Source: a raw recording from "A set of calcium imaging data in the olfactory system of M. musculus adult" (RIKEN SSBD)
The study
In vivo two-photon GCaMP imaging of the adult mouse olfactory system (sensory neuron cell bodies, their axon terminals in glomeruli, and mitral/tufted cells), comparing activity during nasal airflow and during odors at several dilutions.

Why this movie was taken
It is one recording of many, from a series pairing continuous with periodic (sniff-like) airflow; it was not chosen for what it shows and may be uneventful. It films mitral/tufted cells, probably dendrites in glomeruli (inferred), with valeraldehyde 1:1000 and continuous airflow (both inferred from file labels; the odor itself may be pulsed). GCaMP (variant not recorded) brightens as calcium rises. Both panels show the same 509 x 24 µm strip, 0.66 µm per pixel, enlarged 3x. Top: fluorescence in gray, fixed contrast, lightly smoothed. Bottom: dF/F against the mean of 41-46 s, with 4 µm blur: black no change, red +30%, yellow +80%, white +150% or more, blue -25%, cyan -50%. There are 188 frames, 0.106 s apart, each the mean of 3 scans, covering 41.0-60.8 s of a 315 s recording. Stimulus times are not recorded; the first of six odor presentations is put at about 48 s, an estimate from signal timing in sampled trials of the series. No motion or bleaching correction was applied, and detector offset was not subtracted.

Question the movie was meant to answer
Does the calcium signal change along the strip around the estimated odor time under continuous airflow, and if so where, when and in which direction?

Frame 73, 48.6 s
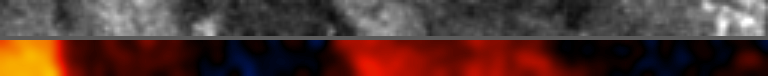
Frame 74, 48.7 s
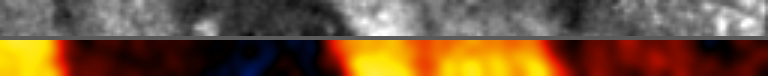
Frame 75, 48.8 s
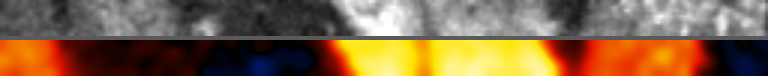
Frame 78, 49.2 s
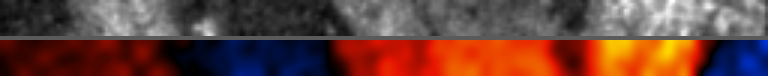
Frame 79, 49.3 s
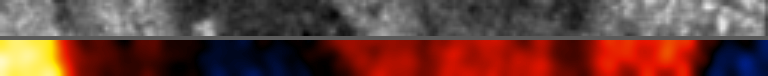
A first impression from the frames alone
Odor response is paced in volleys about 0.64 s apart despite the continuous-airflow label. The end unit's dendrites jump at frames 73, 79 and 85, exactly six frames (about 0.64 s) apart each time, and no fourth volley comes when one would be due near 50.5 s. The followers repeat at a similar interval for two cycles. These units show no clear rhythm of this kind before the odor. The notes report a 0.6 s airflow cycle in the paired sniff-like recording, so this interval is suspiciously close to it. Inference: residual breathing or pump pulsation could gate odor access, or a bulb burst rhythm could be released by odor. Two equal intervals in one trial cannot identify the pacemaker.

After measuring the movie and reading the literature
Odor response in volleys despite steady nasal airflow
In one odor presentation under nominally steady nasal air, four patches of a mouse's smell centre brightened two or three times about 0.65 s apart; whether the odor came in pulses or the tissue made the rhythm is untested, with odor pulses somewhat more likely.

The tests that would name the pacemaker could not be run: there is no odor, pressure or breathing trace, no sensory-terminal movie, and only one of six presentations. The cause is therefore untested.

What is seen is firm. In this mouse olfactory bulb strip, the end patch of mitral/tufted dendrites brightens three times (6 of 6 blocks), at frames 73, 79 and 85. Three other regions brighten twice (32 of 32 blocks), and four regions do not (33 of 33). No block shows such an event elsewhere in the 20 s. All five fitted intervals lie between 0.634 and 0.678 s, mean 0.655 s; the first reader's exact six-frame spacing is partly sampling. Motion, frame repeats, clipping and three-scan averaging cannot produce local, staggered volleys of this length.

A sustained pump leak is unlikely. The paired periodic-airflow movie follows its 1.66 Hz pump strongly in every region; here that rhythm is near noise before and after odor, with an injected-signal detection limit near 10%. Published rat recordings likewise saw no slow rhythm under continuous clean air. Breathing is a poor match, since movement peaks at 2.86 Hz, although the end unit has a weak 1.45 Hz baseline peak.

That leaves pulsed odor or a rhythm made by nose or bulb. I favour pulsed odor, at about one in two. The series stops abruptly, four regions repeat in the same order, volley phase resembles the paired movie in four of four regions, and the record says the odor may be pulsed. Mouse output neurons are known to follow odor pulses at 2 Hz.

Several measurements go against this. The paired movie does not respond at the time of the first volley here, and this movie has no volley at the paired movie's third, so a common clock needs a one-cycle shift. Five of five intervals exceed the pump's 0.601 s. Phase agreement has chance 0.04-0.16 per region and assumes synchronised starts. Lags between regions shrink by one measure and grow by another.

An odor-released rhythm in nose or bulb therefore stays open at about 30%, mostly the bulb-or-nose pacing of the novel case. It would be related to, but different from, sniff-aligned theta in the human bulb. The probable source paper (Iwata et al. 2017, inferred) was not in open text, so its odor-delivery method was not read. Reading it, then comparing period and phase across the other presentations and in sensory terminals, would decide.

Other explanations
1. Odor-released rhythm within the bulb or nasal epithelium, about 30%. For: no measurable airflow rhythm before odor; intervals consistently longer than the pump's; paired movie shows no response at volley-1 time, so no common pulse clock is demonstrated. Against: four regions keep similar lags over both cycles, needing coupling across glomeruli; phase resembles the paired movie. Needs more presentations and sensory-terminal movies; not run, not available.

2. Leaking pump or mislabelled periodic airflow, about 7%. Adding 10% of the paired rhythm exceeds the neighbouring-frequency maximum in 4 of 5 regions; 5% does so clearly in 1 of 5. A sustained pump rhythm is thus below roughly 10% of the paired one outside the odor. During the odor it cannot be measured separately.

3. The animal's own breathing, about 8%. Movement peaks at 2.86 Hz, which may be breathing or aliased heartbeat. No one-to-one match; a 2:1 subharmonic would be 0.70 s. Against the dismissal: the end unit has a weak 1.45 Hz baseline peak (0.69 s).

4. Motion, splicing, frame averaging or display artefact, under 2%. Each frame averages three scans at 28 Hz, which blurs timing to about 0.1 s but cannot make volleys six frames long in 4 of 8 regions with staggered lags. Contrast and gamma distort size, not count. The 20 s excerpt limits repeats.

5. Coincident spontaneous events, about 3%. None in 0 of 71 blocks outside the response.

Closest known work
- PMC9145232 (opened), nearest: mouse M/T cells couple to odor pulsed at 2 Hz (29 of 70 cell-odor pairs, subthreshold) and 20 Hz. Same: output neurons follow odor pulses near this rate. Differs: electrophysiology, breathing mice, known pulses. Left as new: only a three-cycle, 0.65 s volley series in a strip labelled continuous airflow, cause unknown.
- PMC3027679 (opened): tracheotomised rats; continuous deodorised airflow gave no slow LFP rhythm in 27 trials, like the flat baseline here. Differs: rat, LFP, that test without odor.
- PMC8127944 (opened): M/T glomerular calcium follows odor concentration. Differs: awake mice, wide-field, plumes.
- PMC6597857 (opened): inhalation-linked M/T responses can be multiphasic. Differs: single inhalations at 0.25 Hz.
- PMC7378796 (opened): sniff-locking of OSNs and M/T cells in calcium imaging. Differs: its sniff rhythm is not removed as here.
- PMC13330860 (opened in part): human sniff aligns bulb theta that organises odor responses without rapid sniffing; nearest claim of bulb-set pacing. Differs: human, neural recordings, sniff-triggered.

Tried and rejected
- Hidden pump rhythm in the odor-free baseline: not found; the same test finds it strongly in the paired movie.
- Registration of the right-hand dendrites jumped 9-12 px in isolated frames, a registration failure, so only the spot was used.
- Phase alignment with the paired movie as proof of a common clock: rejected. Chance is 0.04-0.16 per region, and the paired movie is silent at volley-1 time.
- Fixed lag as proof of common input: weakened, because half-rise lags grow while fitted lags shrink.
- Six-presentation test: impossible, the file holds one.
- Dim-tissue dips near frames 78 and 83: too small and brief to weigh.
- A check failed on a syntax error and was rerun as a check.

